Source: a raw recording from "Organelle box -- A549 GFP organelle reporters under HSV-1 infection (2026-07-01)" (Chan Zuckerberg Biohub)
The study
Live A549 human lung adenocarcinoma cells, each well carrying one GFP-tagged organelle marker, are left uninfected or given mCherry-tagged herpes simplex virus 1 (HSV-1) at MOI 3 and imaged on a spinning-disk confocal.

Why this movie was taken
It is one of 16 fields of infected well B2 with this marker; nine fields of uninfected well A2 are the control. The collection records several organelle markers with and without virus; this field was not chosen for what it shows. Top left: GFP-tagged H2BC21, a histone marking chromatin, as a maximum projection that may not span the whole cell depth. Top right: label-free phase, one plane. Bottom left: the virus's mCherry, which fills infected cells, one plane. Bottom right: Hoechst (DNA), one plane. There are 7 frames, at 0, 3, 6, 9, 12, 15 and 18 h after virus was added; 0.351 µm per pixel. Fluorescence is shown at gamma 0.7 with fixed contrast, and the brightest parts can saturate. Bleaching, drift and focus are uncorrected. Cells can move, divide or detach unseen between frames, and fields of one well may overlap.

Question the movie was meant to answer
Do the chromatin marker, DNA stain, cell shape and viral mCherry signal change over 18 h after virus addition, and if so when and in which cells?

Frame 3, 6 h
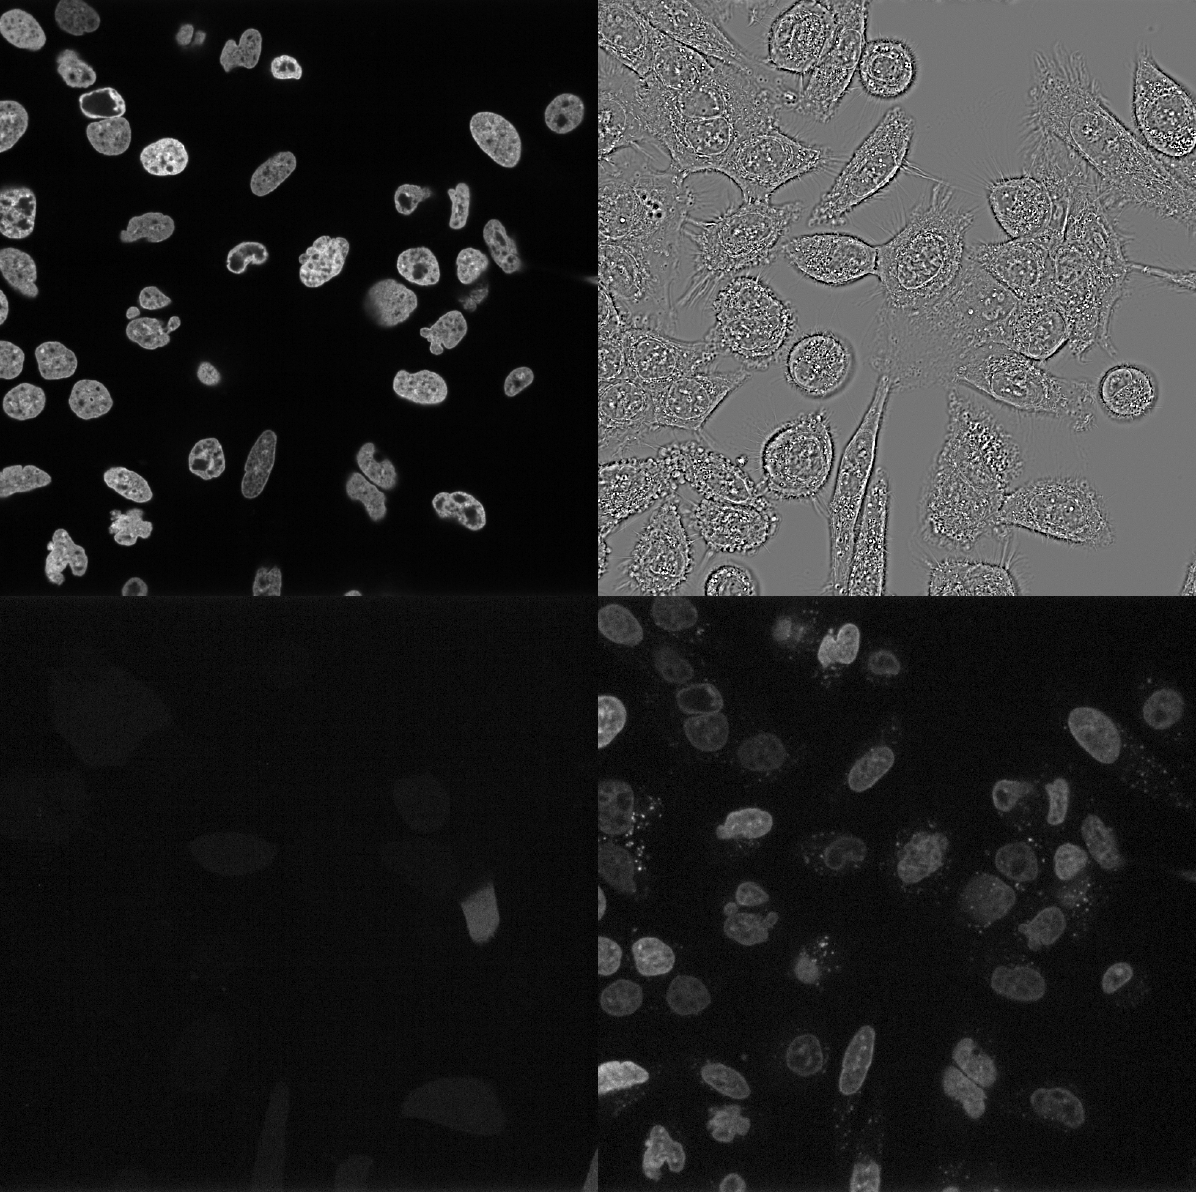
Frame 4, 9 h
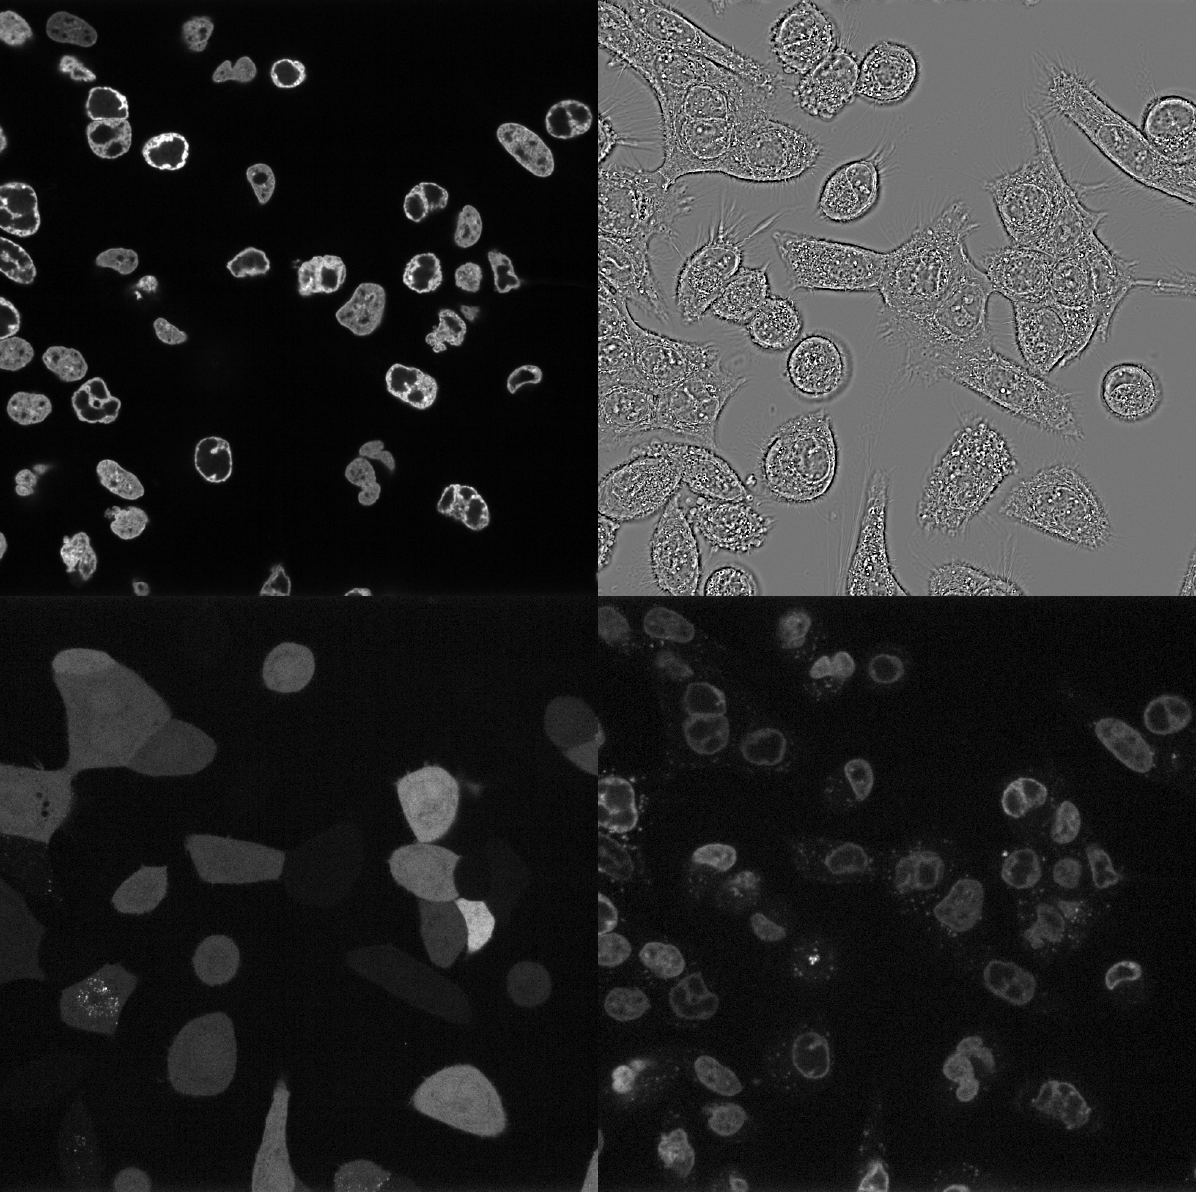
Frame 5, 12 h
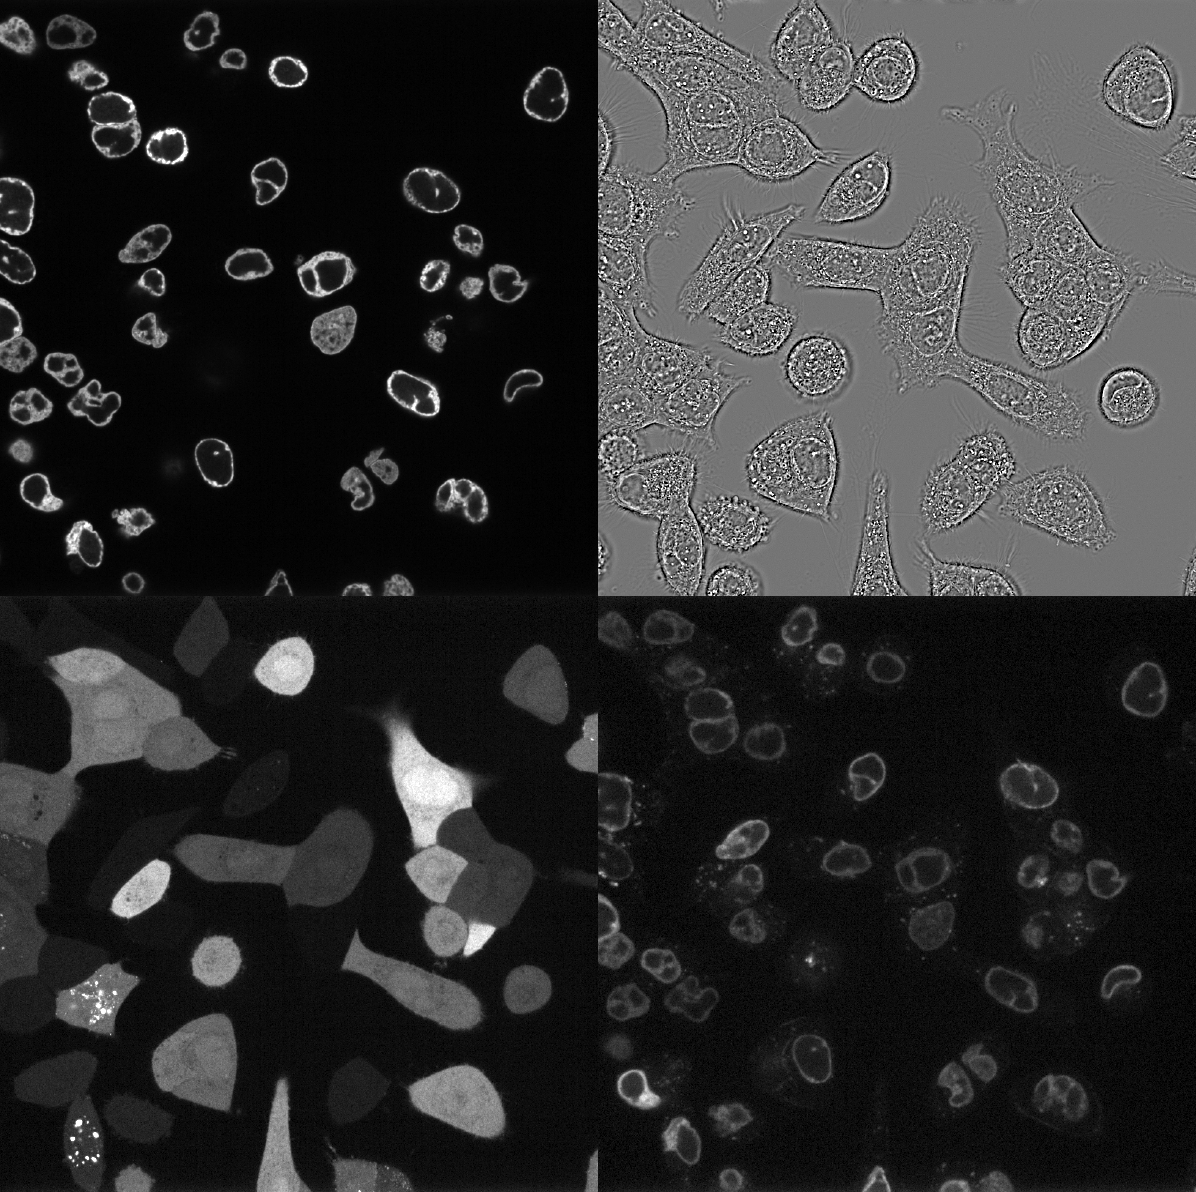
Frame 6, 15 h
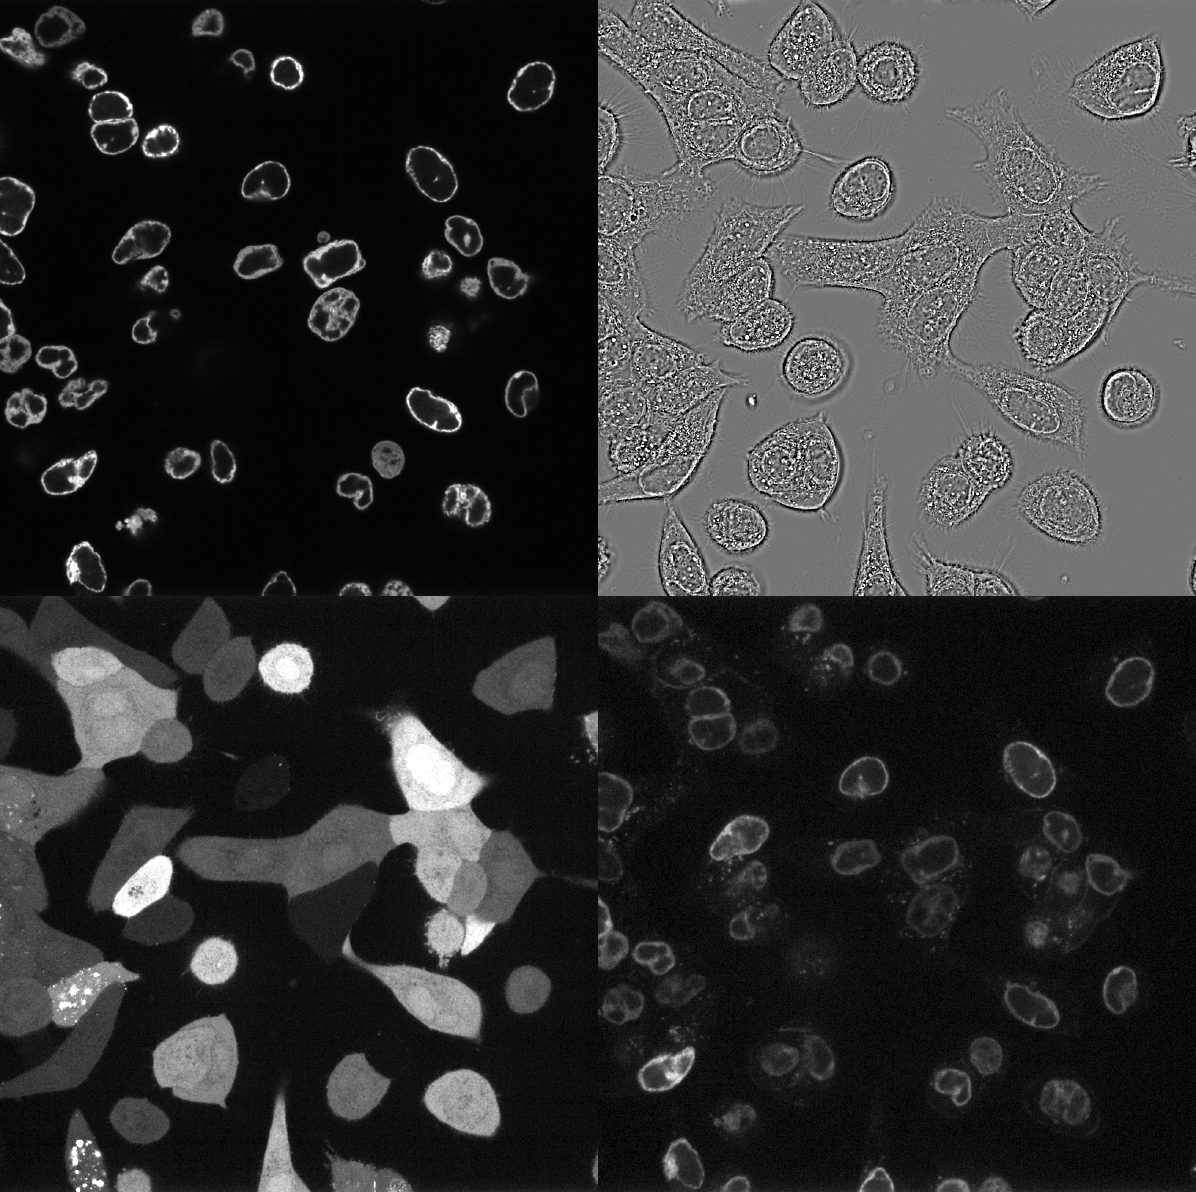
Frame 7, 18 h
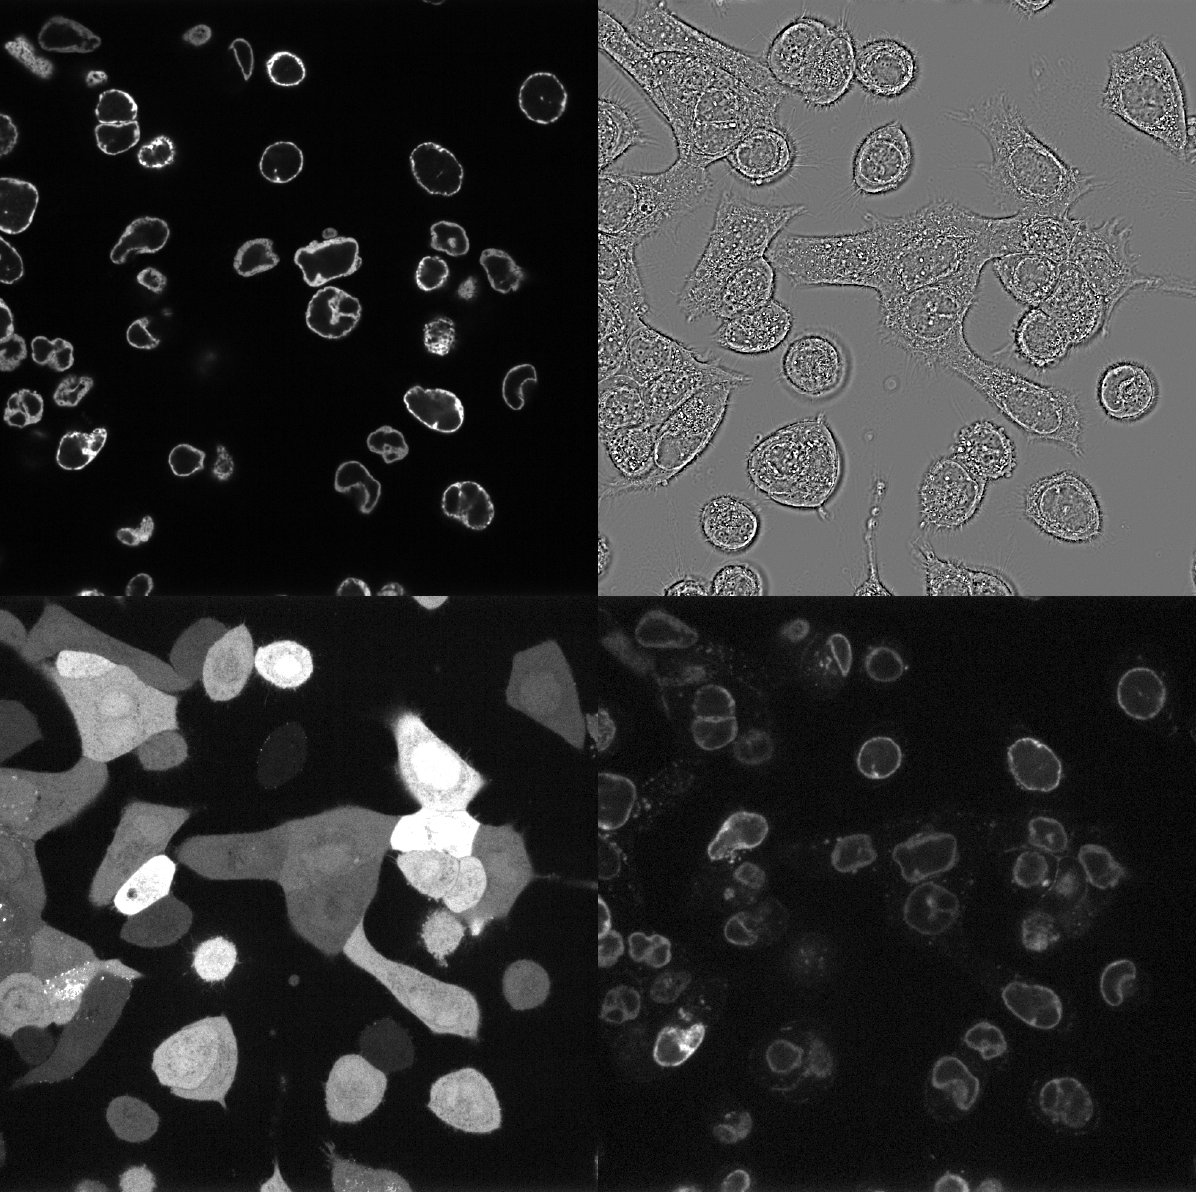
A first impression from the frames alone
A cell's nucleus hollows completely while its viral reporter stays almost flat. From 12 to 18 h this isolated cell stays one of the dimmest mCherry-positive cells, although H2B and Hoechst both form a complete rim. Over the same hours other cells brighten several-fold. Replication compartments are known to displace chromatin, so full hollowing implies a lot of nuclear viral activity. The flat reporter suggests that nuclear takeover and protein output can separate. Possible reasons are host shutoff, a stalled late programme, a virus that has lost or silenced the reporter, or a cell too stressed to translate. This goes beyond late onset, because the gap does not close in six hours.

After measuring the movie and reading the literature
Virus-hollowed nucleus, but hardly any viral reporter
In one herpes-infected cell, and in a second cell found on checking, chromatin is pushed to the edge of the nucleus as in other infected cells, yet the virus's red reporter stays at a tenth or less of the usual level for six hours while most cells that began equally dim become many times brighter.

The test that would settle the cause cannot be run: no viral DNA or second viral protein was stained, and the reporter's promoter is not given.

When HSV-1 replicates, its compartments displace host chromatin to the nuclear edge, the two concurrently in live cells (PMC6832731). The focal cell does this fully. H2B is nearly even at 6 h, opens one cavity at 9 h, two at 12 h, and is a clean ring by 18 h, as is Hoechst. The rim ratio rises from 1.15 to 13.1. None of 589 nucleus-frames in two uninfected fields exceeds 2.

Its mCherry does not follow. Visible at 12 h, it gains only about 1.3-fold in six hours. It is the dimmest of 77 strongly hollowed nuclei (ratio >4) in four infected fields at 18 h, at 9% of their median. With a looser cut (>2) it is second of 98 at 18 h and fourth of 96 at 15 h. The first reader's pixels are right, though "flat" should be "nearly flat".

A nucleus below it proved informative. In B_2_1 another cell is hollow at 9 and 12 h in H2B and single-plane Hoechst, with mCherry only 3-4 above the neighbouring gap, and 11 at 18 h. Unlike the focal cell, its hollowing recedes. That gives two checked cells, in four fields of one well.

A late start is not enough. Of 17 cells equally dim at 12 h, 12 became 6.4-31 times brighter and 5 gained under threefold. Matched also for strong hollowing, 4 of 6 climbed at least ninefold. I do not claim a separate slow class: several slow tracks had fragmented nuclei or doubtful links. Plateaus themselves are common in bright cells. Projection cannot create a cavity, and single-plane Hoechst agrees; mCherry has no z-stack, but nucleus and cytoplasm are equally dim.

Rim ratio and mCherry are weakly correlated in infected nuclei (0.28 falling to 0.10), so hollowing does not meter output. Known work shows persistent brightness differences linked to initiating genome number (PMC5161387), and low-late-protein cells with genome copies similar to productive ones (PMC12153267). I favour an extreme of this spread (40%), then reporter failure (30%), which the second cell makes more plausible, then a post-replication block (20%). Separation of nuclear takeover from viral protein output in general is unproven: only one reporter was seen.

There is no source paper. I found no same-cell report of hollowing with persistently low reporter; the ingredients are known, so this is a new case of a known kind. The deciding test is fixing such cells and staining ICP8, a late glycoprotein and viral DNA including the mCherry insert.

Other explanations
1. Reporter-specific failure (cassette lost, rearranged or silenced; other proteins normal), about 30%, raised after finding the second cell. For: hollow at 9-12 h with mCherry only 3-4 above gap. Against: focal signal is clearly above zero; at MOI 3 co-infection often supplies a working cassette. Untested.
2. Arrest of late expression or translation after replication begins, about 20%. For: focal reporter stops within 3 h of appearing; second nucleus shrinks and loses hollowness. Against: focal H2B signal fold 12-18 h, 0.71 (168/238), is within the 10-90% range 0.60-1.02, so no special decline; brightly reporting cells round too. Untested.
3. Late onset, about 5%: 12 of 17 equally dim cells, and 4 of 6 equally hollow and dim, rose at least 6-fold.
4. Focus, projection or out-of-plane signal, about 3%. GFP is a maximum projection, but projecting would fill a cavity rather than make one, and single-plane Hoechst shows the same ring. mCherry is one plane; nucleus and cytoplasm are equally dim at 12 h (19.9, 19.9), over three frames. No z-stack of mCherry exists, so not fully excluded.
5. Non-viral nuclear change, about 2%: absent in 2 control fields.
Saturation does not apply (grey 24-29 of 255); bleaching would not spare neighbours.

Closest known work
Nearest: PMC5161387 (opened by passages): CMV-driven mCherry HSV-1 followed 16 h; relative brightness per cell persists and correlates with initiating genome number and viral gene expression. Same: persistently dim infected cells. Left as new: pairing with full host-chromatin hollowing in the same live cell, not in the passages read.
PMC12153267 (opened): sorted Venus-Us11 cells; fraction f3, low in late protein, has genome copies not significantly different from f4 yet barely makes infectious virus. Closest to the idea; no live nuclei.
PMC5671993 (opened): mCherry HSV-1 time-lapse and, in separately fixed cells, compartment size variability.
PMC6832731 (opened): compartment growth and marginalisation concurrent, live H2B-ECFP; no low-reporter class in passages read.
PMC6570482 (opened): highly variable rate and level; ICP4-positive cells with nuclear IRF3 were judged aborted before compartments.
PMC7948757 (opened): dual-reporter staging.
PMC10317221 (opened): VP22-null virus replicates with minimal structural protein but no rounding; a mutant population.
PMC13757682 (abstract only): review of nuclear remodelling.

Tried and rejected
Late onset by 12 h matching: rejected as sufficient. Focus: unlikely. An automatic cell mask failed at 18 h in a check (net 13.4, background contaminated) and was redone with the outline shown in a check. "Plateaus are rare": rejected. Special H2B loss: not seen. My first draft's "slow class" of 5 of 17: withdrawn; three of the five (two B_2_5 cells and B_2_1 at 301,146) were fragmented or not hollow at 12 h, and the last may be a mislink by 18 h (a check image). My first draft's "none dimmer" holds only for ratio >4. Field overlap by frame-1 cross-correlation gave best values 0.47-0.73 on tiny overlaps near the allowed minimum: no convincing overlap, but not excluded. Literature searches for the same-cell dissociation found none.

